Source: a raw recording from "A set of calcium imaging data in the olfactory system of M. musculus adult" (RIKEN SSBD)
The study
Two-photon GCaMP imaging in living adult mice of olfactory sensory neurons and of mitral/tufted cell dendrites in olfactory bulb glomeruli, under controlled nasal airflow and odor presentation. Series vary airflow rate, odor, dilution, and periodic versus continuous airflow.

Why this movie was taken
It is one trial of many, not chosen for what it shows. The field is olfactory bulb glomeruli, signal from mitral/tufted dendrites (inferred); GCaMP variant not recorded. Odor: amyl acetate 1:2000 (from file label). Artificial sniffing, one cycle per 0.6 s (inferred). Odor onset is not recorded; about 43 s is inferred from other sampled trials. Both panels show the same 481 x 24 µm strip, 0.66 µm per pixel, enlarged 3x. Top, gray: fluorescence. Bottom: dF/F against the 36-41 s mean, 4 µm blur: black no change, red +30%, yellow +80%, white +150% or more (clipped), blue -25%, cyan -50%. 256 frames, 0.109 s apart, each the mean of 3 scans, covering 36.0-63.9 s of a 70 s recording. No motion or bleaching correction; detector offset not subtracted.

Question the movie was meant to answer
Does fluorescence in this strip change around odor presentation or with the sniff cycle, and if so where, when and in which direction?

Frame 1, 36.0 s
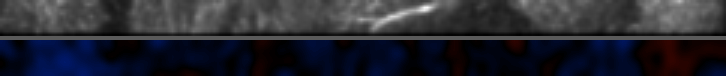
The strip crosses the glomerular layer of the olfactory bulb, where axons of olfactory sensory neurons expressing the same receptor converge and excite the apical dendritic tufts of mitral and tufted cells. Periglomerular and short-axon cells inhibit both sides of that synapse, so an odor can raise calcium in some glomeruli and lower it in others. GCaMP, inferred to be in the mitral/tufted dendrites, reports calcium entering through synaptic receptors and voltage-gated channels. Here, broad patches of textured neuropil, probably separate glomeruli, are divided by dim gaps where labelled dendrites are sparse, and one thin, bright process, perhaps a dendrite, runs beside such a gap.

Artificial sniffing probably draws air through the nose every 0.6 s; airflow alone can drive sensory neurons mechanically, as other work shows. The trial asks how amyl acetate, expected near 43 s, changes this activity.

For now the dendrites are near rest. Most lie close to or slightly below their own mean, while one neuropil patch at an end of the strip is modestly above it and one near the other end modestly below. This frame is part of the baseline, so small deviations are expected; they could be sniff-phase activity, spontaneous firing, noise or slight tissue movement, and one frame cannot separate these.

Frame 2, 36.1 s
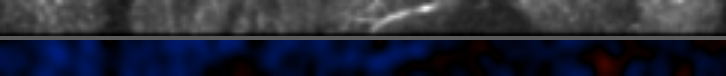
The dendrites remain in their pre-odor resting state, with no glomerulus clearly activated. Over this single 0.1 s step, calcium signal sits slightly below its mean across more of the neuropil, in several patches on the far side of the bright process as well as the one already low. The end patch that was modestly above its mean has mostly returned to it, while a small spot in the neighbouring neuropil is now raised.

A dip shared by several glomeruli could be the low phase of the sniff cycle, when receptor input and dendritic calcium fall together, but slight tissue movement or noise would look similar, and it needs to recur about every 0.6 s to count. The end patch's quick loss weakens the idea that it held a strong calcium transient, since GCaMP signals usually take longer than one frame to decay; noise or movement probably contributed.

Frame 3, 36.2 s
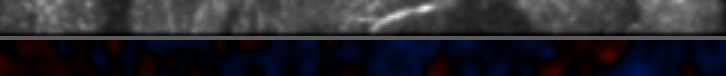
The dendrites are still at rest before the odor, and the shared dip has already lifted in most of the strip. Within 0.1 s the first end patch climbed about 8%, from 7% below its mean to just above it; the neuropil across the first dim gap climbed about 6%, and the middle neuropil, the bright process and the neuropil beyond it rose by about 3%. Tissue at the process stays slightly below its mean. Only the far end patch and the dim tissue just beyond the process failed to join, slipping by about 1%. The small raised spot beside the far end patch remains, roughly where it was.

A rise in the same direction across several glomeruli suits a new pulse of airflow exciting sensory neurons, which depolarize the tufts quickly enough for GCaMP to respond in one frame. It is at least as large as the dip before it. A slight tissue movement could still be shared in the same way, and a rhythm needs repeats. The first test is whether the dip returns near 36.7 s.

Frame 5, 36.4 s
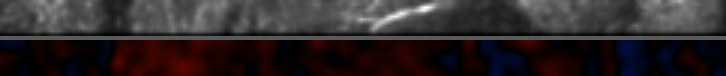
The dendrites between the first dim gap and the bright process now share a small calcium rise, still before the expected odor. In the patch bordering the gap the signal went from its mean to about 7% above within one frame and stayed near 6% in the next; the bright process rose to about 3-4%, and the neuropil between them only to 2-3%. A fast rise that holds suits GCaMP in tufts depolarized by receptor input, perhaps as a sniff draws air through the nose, though spontaneous glomerular activity is possible. The end patch across the gap crossed its mean sooner, reached about 3% and is already falling, while tissue beyond the process rose by 2% or less, so any drive is uneven among glomeruli.

The texture barely moves, which argues against a large sideways shift but not against a small change in focus. The raised spot I favoured earlier shifted along the edge of a dim gap and then vanished, so noise or edge movement now explains it better. A sniff-driven rise should recur near 36.9 s.

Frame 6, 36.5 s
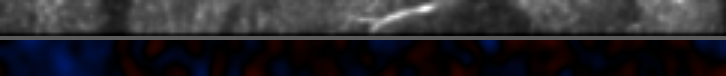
The small shared calcium rise has ended: within 0.1 s the dendrites bordering the first dim gap fell from about 6% above their mean to it, and the bright process fell with them. The end patch across the gap, which turned down one frame earlier, is now nearly 5% below its mean.

The neuropil on the two sides of the gap falls together but not quite in step, and each side stays fairly uniform within its borders, as expected if separate glomeruli lose receptor input late in the same sniff. Since the low at 36.0-36.1 s, the signal has risen and fallen within about half a second, close to the inferred 0.6 s cycle. The fall is fast for GCaMP, but it is small, and GCaMP6f resolves sniff-locked glomerular signals in other mice (PMC7378796), so its speed alone does not rule out calcium. A slight focus change paced by airflow remains possible. Periglomerular inhibition could help to end the rise, but nothing here singles it out. The odor is still not expected for several seconds.

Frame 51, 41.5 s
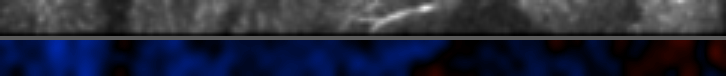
The dendrites are still in their pre-odor state, with no lasting change in resting calcium, but they are following a steady rhythm of 0.60 s, matching the inferred artificial sniff. From 36.5 to 41.5 s every cycle carries calcium up and then down, by about 6% either side of the mean in the first end patch and the neuropil bordering the first gap, 5% in the bright process, 2-3% in the middle neuropil and beyond the process, and only 1% in the dim tissue just past it. The two-frame rise at 36.3-36.4 s belongs to this series. The first end patch also swells for two cycles, to 10-13% near 37.5-38.2 s.

Probably each pulse of air mechanically excites sensory neurons, which weakly drive these tufts; airflow-evoked sensory firing contributes to resting glomerular activity in other mice (PMC13116878). The glomeruli keep different phases: the first end patch leads, the gap neuropil follows by about 0.03 s, neuropil beyond the process by about 0.05 s and the far end patch by about 0.14 s. Sideways movement at this rhythm is under 0.2 µm, but a rhythmic focus change cannot be excluded.

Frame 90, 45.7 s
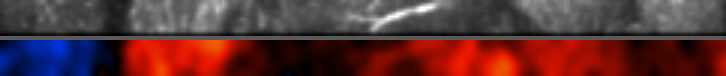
The dendrites have entered a sustained, glomerulus-specific response, probably to amyl acetate. Tissue beyond the bright process rose first, at 43.4 s, with the process close behind. The middle neuropil peaked near 19% at 43.7 s, then settled at 5-8%, as if inhibition or depression cut its drive. Neuropil bordering the first gap stayed at baseline until 44.1 s, one sniff later, then climbed to 30-37%. Odor-activated sensory neurons probably release glutamate onto these tufts; weaker odor sensitivity or early inhibition could delay the late glomerulus. The process gained about 25%, which supports its being a dendrite.

The first end patch went the other way: from about 43 s even its sniff peaks stay below its mean, averaging 8% below. Inhibition from activated neighbours is a good candidate, since interglomerular inhibition can suppress mitral/tufted glomeruli (PMC11908152), but nothing here reports it. The far end patch rises only 5-9%.

Sniffs still pace the response. Beyond the process the rhythm grew about fourfold, to roughly 20% from trough to peak, while it hardly changed at the first gap; movement shared by the field would not do that.

I earlier took the dim tissue beyond the process as sparsely labelled; it contains responsive dendrites.

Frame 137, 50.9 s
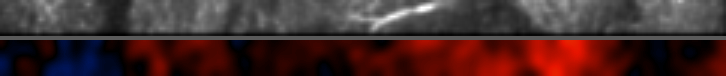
The response is fading, but at different rates in different glomeruli. Dendrites bordering the first dim gap, which peaked near 37% at 46.0 s, average about 9% over the last sniff cycle, so the loss is not one sniff's low phase. Tissue beyond the bright process has lost only about half its rise and is now the most active part of the strip, still peaking with every sniff. Sensory neurons may be adapting, as prolonged odor reduces peripheral input in other mice (PMC4585128); growing inhibition is also possible. Odor removal is less likely while neighbours still respond. A bleaching loss shared by all glomeruli would not explain the difference.

Sniff modulation is clear in the dendrites beyond the process: their calcium bottoms near 50.6 s and recovers by 50.8-50.9 s, with little visible shift in texture. The first end patch keeps the same rhythm, with troughs 7-8% below its mean at 50.4-50.5 s and a peak back at its mean by 50.8 s. Its average eased from about 8% to about 4% below near 48.3 s and then held there. It therefore receives airflow drive throughout, riding on a lowered level: partial inhibition that relaxes with the odor response would fit, though weaker airflow drive could too.

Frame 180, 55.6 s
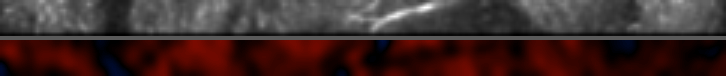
The odor drive has just failed in the glomeruli that still had it. Beyond the bright process, dendrites kept peaking at 18-25% in each sniff until 55.0 s, when they reached about 20%; at the sniff peak due near 55.6 s they reach only 8%. The dim tissue before them, slowly declining until then, drops from 13% to 7%. A loss within one sniff, about 12 s after the response began, suggests odor removal more than adaptation, which had been gradual. The neuropil at the first dim gap, already nearly spent, sank to its mean near 54 s, then followed airflow again between about 1% and 10%.

The first end patch swings the other way, from 10% below its mean at 55.25 s to 7% above it at 55.6 s, its highest since before the odor. Its suppression has therefore eased just as the others' excitation ended, as expected if active neighbours had been inhibiting it, though the movie reports no inhibition directly. Its rhythm is as strong as before the odor, so airflow probably continues, and it again leads the tissue beyond the process. An airflow-locked focus change could add to the swing, but not easily to these opposite changes.

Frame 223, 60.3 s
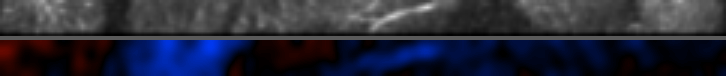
The odor response has ended and, in the glomerulus bordering the first dim gap, reversed into suppression. Its dendrites still peaked at 7-10% with the sniffs up to 56.1 s, dropped below their pre-odor mean from 56.4 s and settled 15-19% below it after 58.3 s, with only weak modulation. For calcium to fall this far, the resting dendrites must have carried ongoing activity, probably airflow-driven. After strong activation sensory neurons can stay less excitable, and dopamine and GABA from glomerular interneurons can reduce their glutamate release (PMC7304284); either could hold the tufts down. The bright process falls alongside, to about 15% below, while tissue beyond it is only 4% below.

Other elements are excited after the odor. The far end patch, nearly silent before, rises to 16% at 56.9 s and returns within about two seconds. A rounded body about 10 µm across at its edge brightens from 55.8 s by 20-30% and fades by about 60 s; it could be a juxtaglomerular cell, a class in which odor-offset responses are known (PMC3578271), or a process coming into focus.

The first end patch swings around its mean again, so airflow probably continues. The middle neuropil, after one 12% peak at 56.2 s, stays near its mean, arguing against uniform bleaching.

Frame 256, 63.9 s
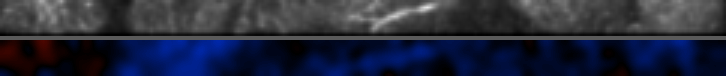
The glomerulus bordering the first dim gap is still suppressed about 20 s after the odor response began, but the suppression has eased slightly and sniff modulation is clearer in it. Its average crept from about 16% to 13-14% below the pre-odor mean while its rhythm grew from about 2% to 3% either side. In the last sniff it runs from about 8% below at 63.4 s to 15% below at 63.7-63.8 s, then starts to recover. Receptor drive is probably returning to these tufts, though lasting presynaptic inhibition or reduced sensory-neuron excitability could still hold them down. The bright process shows the same partial recovery.

The first end patch goes from about 4% above its mean to 7% below and rebounds at 63.9 s, in step with the 0.6 s rhythm it has kept throughout. It still leads, by about 0.07 s over tissue beyond the process, supporting glomerulus-specific timing, although airflow-locked focus change remains possible.

The far end patch briefly reaches 7-8% in two sniffs near 61.7-62.4 s, then ends about 6% below its mean. Tissue beyond the process holds steady near 4% below, and the middle neuropil dips only at its normal sniff trough. Neither keeps declining, so progressive bleaching explains little of the local suppression.

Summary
Olfactory sensory neuron axons excite mitral/tufted dendrites within glomeruli, while local interneurons inhibit both, so neighbouring glomeruli can respond in opposite directions. Before the odor (36-43 s), calcium already followed a steady 0.60 s rhythm, strongest in the first end patch and at the first dim gap (about 6% either side of the mean). Airflow-driven receptor input probably causes it. At 43.4 s dendrites beyond the bright process rose, by 30-40% within a second; the middle neuropil rose only transiently, and the first-gap glomerulus joined one sniff later, at 44.1 s, reaching about 37%. The first end patch was meanwhile pushed about 8% below its mean.

The excitation then faded, fastest at the first gap, probably through adaptation or growing inhibition. At about 55.3 s the remaining response was lost within one sniff, probably at odor removal, and the first end patch was released above its mean. The far end patch and a cell-sized body at its edge then brightened for a few seconds. The first-gap glomerulus and the bright process sank 15-19% and about 15% below baseline and recovered only slightly by 63.9 s. These sizes are lower bounds, because the detector offset was not subtracted.

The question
Yes, fluorescence changes around odor presentation. It rises from 43.4 s beyond the bright process and from 44.1 s at the first gap, falls in the first end patch from about 43 s to 55.3 s, and falls below baseline at the first gap after 56.4 s. Staggered onsets, opposite signs and the abrupt end argue against bleaching, but one trial with unrecorded odor timing cannot prove cause.

Yes, it also changes at the inferred sniff period, in every cycle before the odor and through to the end, with its own size and phase in each region. The rhythm grew about fourfold beyond the process during the odor while staying similar at the first gap, and sideways movement at that period was under 0.2 µm. This favours neural activity, but airflow was not recorded and an airflow-locked focus change may contribute.

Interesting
1. The responses differ in onset and decay: the first-gap glomerulus starts one sniff late and averages only about 9% by 50.9 s, while tissue beyond the process responds until 55 s. Receptor affinity, adaptation or presynaptic inhibition could differ. I am confident of the difference, not of its cause. Imaging sensory axons and dendrites together, with GABA-B and D2 receptor blockade, would help.

2. The first-gap glomerulus outlasts its excitation with suppression, 8-15% below baseline in the last sniff, with a weakened rhythm. This could mean reduced sensory-neuron excitability or lasting inhibition of airflow-driven activity. I am fairly confident that it is local, because tissue beyond the process stays steady near 4% below. Blank-odor trials, a calcium-insensitive reference and airflow withdrawal would test the cause.

3. The first end patch is suppressed for as long as its neighbours are excited, keeps its rhythm throughout and is released when they stop, which suggests lateral inhibition. Its sniff peaks lead tissue beyond the process by 0.05-0.07 s and the far end patch by about 0.15 s. I am moderately confident of the timing, less of the mechanism. Faster imaging aligned to recorded airflow, at several sniff rates, could test both.

4. After the odor, the far end patch rises by 16% and the body at its edge by 20-30%. Odor-offset responses are known in juxtaglomerular neurons (PMC3578271). With one trial, a focus change cannot be excluded; varying odor duration would show whether the rise tracks offset.

